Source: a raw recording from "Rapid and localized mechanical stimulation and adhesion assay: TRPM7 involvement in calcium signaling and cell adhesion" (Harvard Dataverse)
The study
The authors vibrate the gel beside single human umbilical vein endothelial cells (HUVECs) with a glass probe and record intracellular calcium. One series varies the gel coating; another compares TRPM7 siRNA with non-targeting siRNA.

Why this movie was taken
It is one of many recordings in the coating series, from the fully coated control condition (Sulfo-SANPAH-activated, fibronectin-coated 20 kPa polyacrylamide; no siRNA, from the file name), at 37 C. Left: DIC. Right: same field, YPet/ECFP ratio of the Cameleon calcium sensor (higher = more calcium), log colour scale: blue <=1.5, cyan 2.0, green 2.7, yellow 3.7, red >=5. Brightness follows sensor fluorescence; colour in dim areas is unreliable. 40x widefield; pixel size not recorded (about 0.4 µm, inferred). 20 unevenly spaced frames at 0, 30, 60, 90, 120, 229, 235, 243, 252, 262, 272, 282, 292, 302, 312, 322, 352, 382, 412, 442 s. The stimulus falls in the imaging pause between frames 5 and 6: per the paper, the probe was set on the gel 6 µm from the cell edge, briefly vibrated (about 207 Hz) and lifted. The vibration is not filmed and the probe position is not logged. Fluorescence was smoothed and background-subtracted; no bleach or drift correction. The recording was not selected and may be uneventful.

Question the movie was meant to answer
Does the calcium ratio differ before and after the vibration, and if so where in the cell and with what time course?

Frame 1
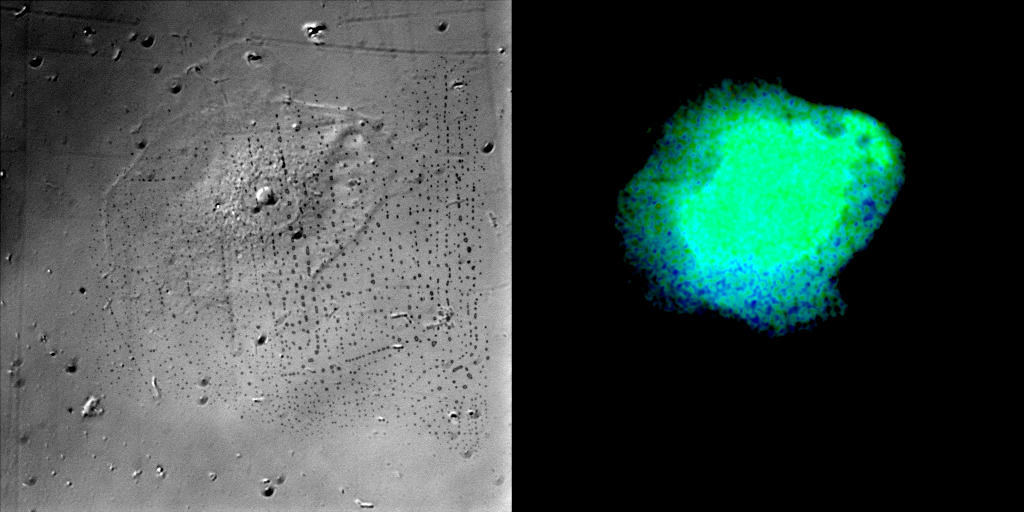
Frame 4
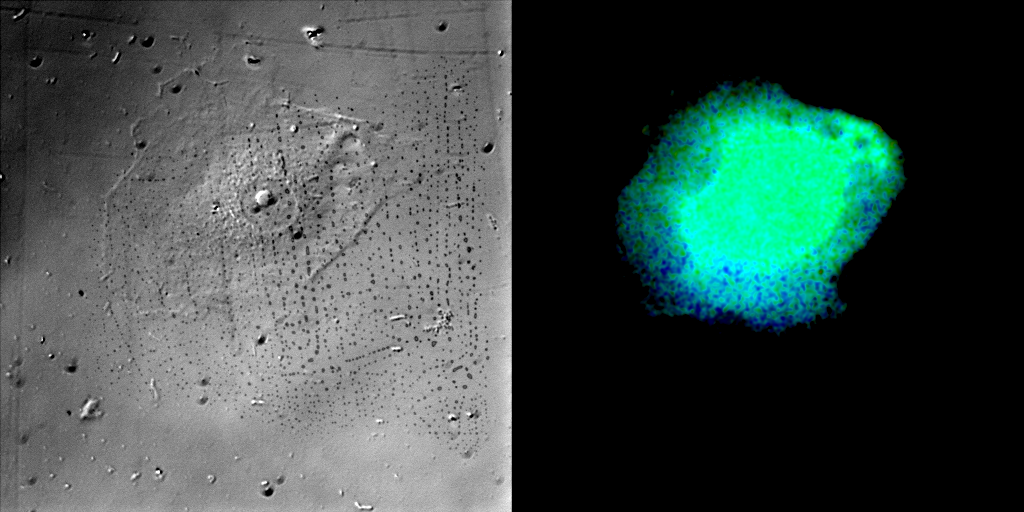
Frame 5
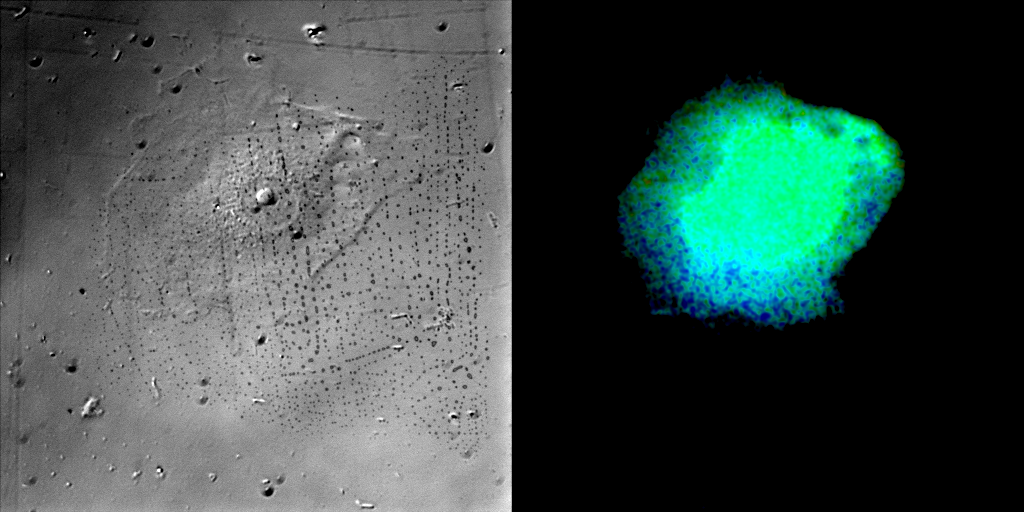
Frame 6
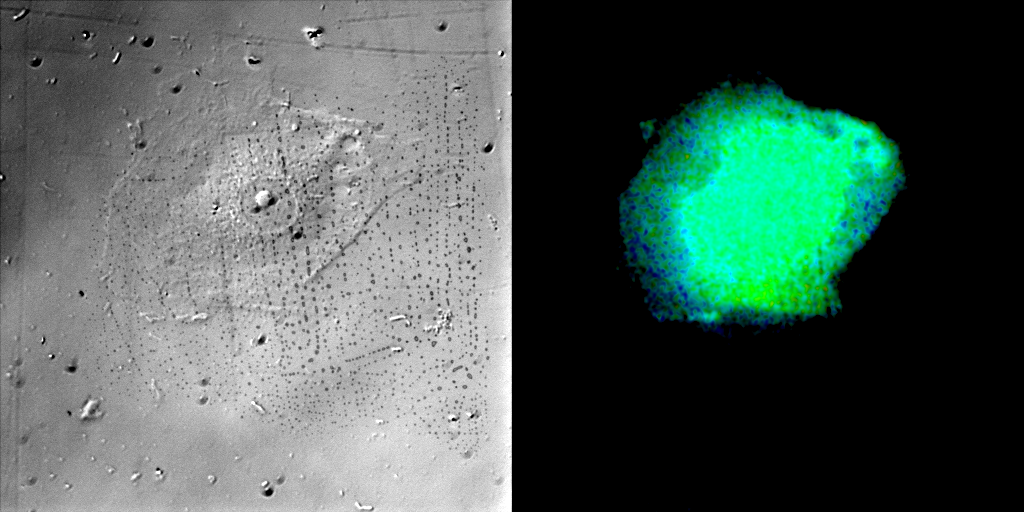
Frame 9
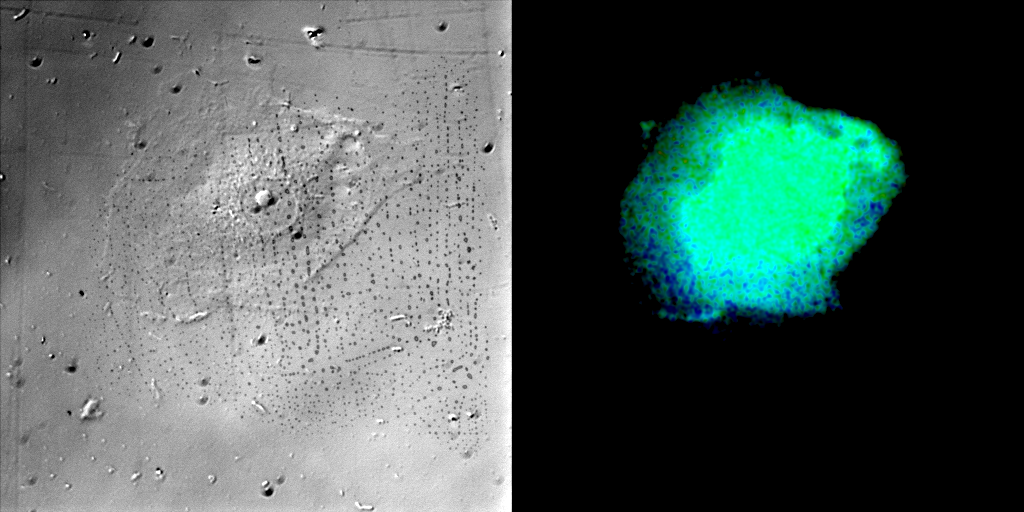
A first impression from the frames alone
One-sided calcium rise that fades in place without recruiting the rest of a fully coated cell. Seen: at 229 s (frame 6) the broad lamella reads about 2.4 to 2.7, against about 2.0 at 120 s. The rise grades roughly 30 µm inward while the far side stays at baseline. By 235 s over four fifths is gone, a small residue remains in the same place, and it levels off by 243 s. Known: in earlier HUVEC gel-vibration work most untreated cells responded as a whole and a minority locally. Inference: local entry probably did not trigger regenerative ER release. A wider rise that recovered last at its source, during the unfilmed pause, would look the same.

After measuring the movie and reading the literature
Brief one-sided calcium rise after gel vibration
In this one blood-vessel cell, one edge showed a modest calcium rise just after the gel beside it was vibrated, mostly gone six seconds later and not seen to spread on film, which the source paper describes as the usual response.

What cannot be tested comes first. The vibration and up to 109 s around it were not filmed, the probe position is not logged, the two sensor channels are not separate, and there is no sham, calcium-free or store-depletion control. Cause and mechanism are therefore untested in this cell.

The first reader's observation holds. After the pause the lower lamella reports more calcium: the ratio goes from about 1.96 to 2.53 in a 50-pixel circle, and the lower rim rises 18.7 baseline SD. The rise grades inward over about 33 µm, if a pixel is 0.4 µm, with a soft boundary: rows 200-240 are still 2.5% up. The upper half and the nuclear region do not clearly change. By 235 s 77-82% is gone, depending on the baseline, and by 243 s it is nearly level. The profile does not widen: 14.9, 14.4, then 12.5 µm, with overlapping or lower intervals.

Processing is an unlikely source. Equally dim pixels elsewhere changed 0.6% against 22.4% in the rim, and almost no rim pixels sit at the colour floor. Smoothing of 1.5 px is far below the width seen. The lower edge withdrew slightly across the pause, but that persists while calcium recovers.

All five other movies show a one-sided first frame. Three stay local, including an uncoated and a low-fibronectin cell, and two fully coated cells show later far-side rises. Those two are imperfect evidence of recruitment: one had earlier spontaneous activity on that side, and in the other a neighbour lit up in the same frame. The response here is small for fully coated cells: RelDiff 0.28 against 1.34-1.53 in the other three.

Local entry cleared in place fits. So does a wider rise already retreating: 0430-C4 does this on film and comes to resemble frame 6 here. Every comparison cell fell more slowly at first, so imaging here probably began on the falling limb and the peak was missed.

The source paper already says this. For fully coated controls it describes, in most cases, a transient rise near the probe, weaker farther away, and calls it typical. The contrast with mostly global responses comes from an older device; that study found 20% of controls local and showed that several different inhibitors make responses local, so locality does not by itself show that store release was absent. Only one cell's width and decay are added. Interest is low.

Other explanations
(1) A larger or wider rise, possibly with ER release, already retreating to its source when imaging resumed (about 25%). For: in 0430-C4 (same coating) a rise over most of the cell shrinks back to the stimulated end on film. By frame 9, 20 s after resumption, its radial profile (15, 17, 17, 11, 6, 2%) resembles this frame 6 (rms 4.1%, r 0.89; images). The fast decay and the slight narrowing by frame 8 here also fit. Against: C4's rise only about halves in the next 10 s, while this one loses 77% in 6 s; FN-C7 frame 6 fits better (rms 1.3%, r 0.99).

(2) Edge retraction or background error (about 3%). For: dim lamella, edge withdrawal, new ridge. Against: matched dim pixels elsewhere do not change; the edge change persists and the ratio does not.

(3) Spontaneous event (about 2%). For: 0430-C3 has a one-sided rise at 120 s, before stimulation. Against: none in five baseline frames here, and all six movies show a rise right after the pause.

Sham contact cannot be separated from vibration. The paper reports no significant signal at 0.5-1 Hz.

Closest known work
PMC4422584 (opened) is nearest: same dataset, same local transient, described as typical. What is left as new is only a width and decay for one cell.

PMC3203865 (opened): earlier HUVEC work with lateral vibration and the probe pushed 25 µm into the gel. Of controls, 80% responded globally and 20% locally (Fig 2B, Video S6). EGTA abolished most responses; thapsigargin or U73122 made most of them local, and so did gadolinium and ML-7. Same: the local class with little or no distal rise. Differs: stimulus, proportion of global responses, and drugs tested there and not here. Because several different blocks give local responses, locality alone does not identify the mechanism.

PMC6692577 (abstract opening only): endothelial TRPV4 influx activating store release for wider activity, the opposite outcome.

PMC8429465 (abstract opening only): TRPM7 calcium influx at membrane microdomains; a different method.

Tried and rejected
Drift, focus and repeated frames: DIC shift at most 0.2 px, sharpness steady. Background error and blue-floor clipping: matched dim pixels elsewhere +0.6% against +22.4% in the rim. Edge-thickness artefact: the edge change persists while the ratio recovers. Spread during decay: bootstrap widths do not grow. Faint upper-half recruitment: 1.2 SD; the same analysis detects strong far-side rises in 0430-C3 and C4. Coating specificity: one uncoated and one low-fibronectin cell show a local rise too. Correction to my first version: all five comparison movies, not four, decayed more slowly at first. Literature searches led back to the same group's two papers.

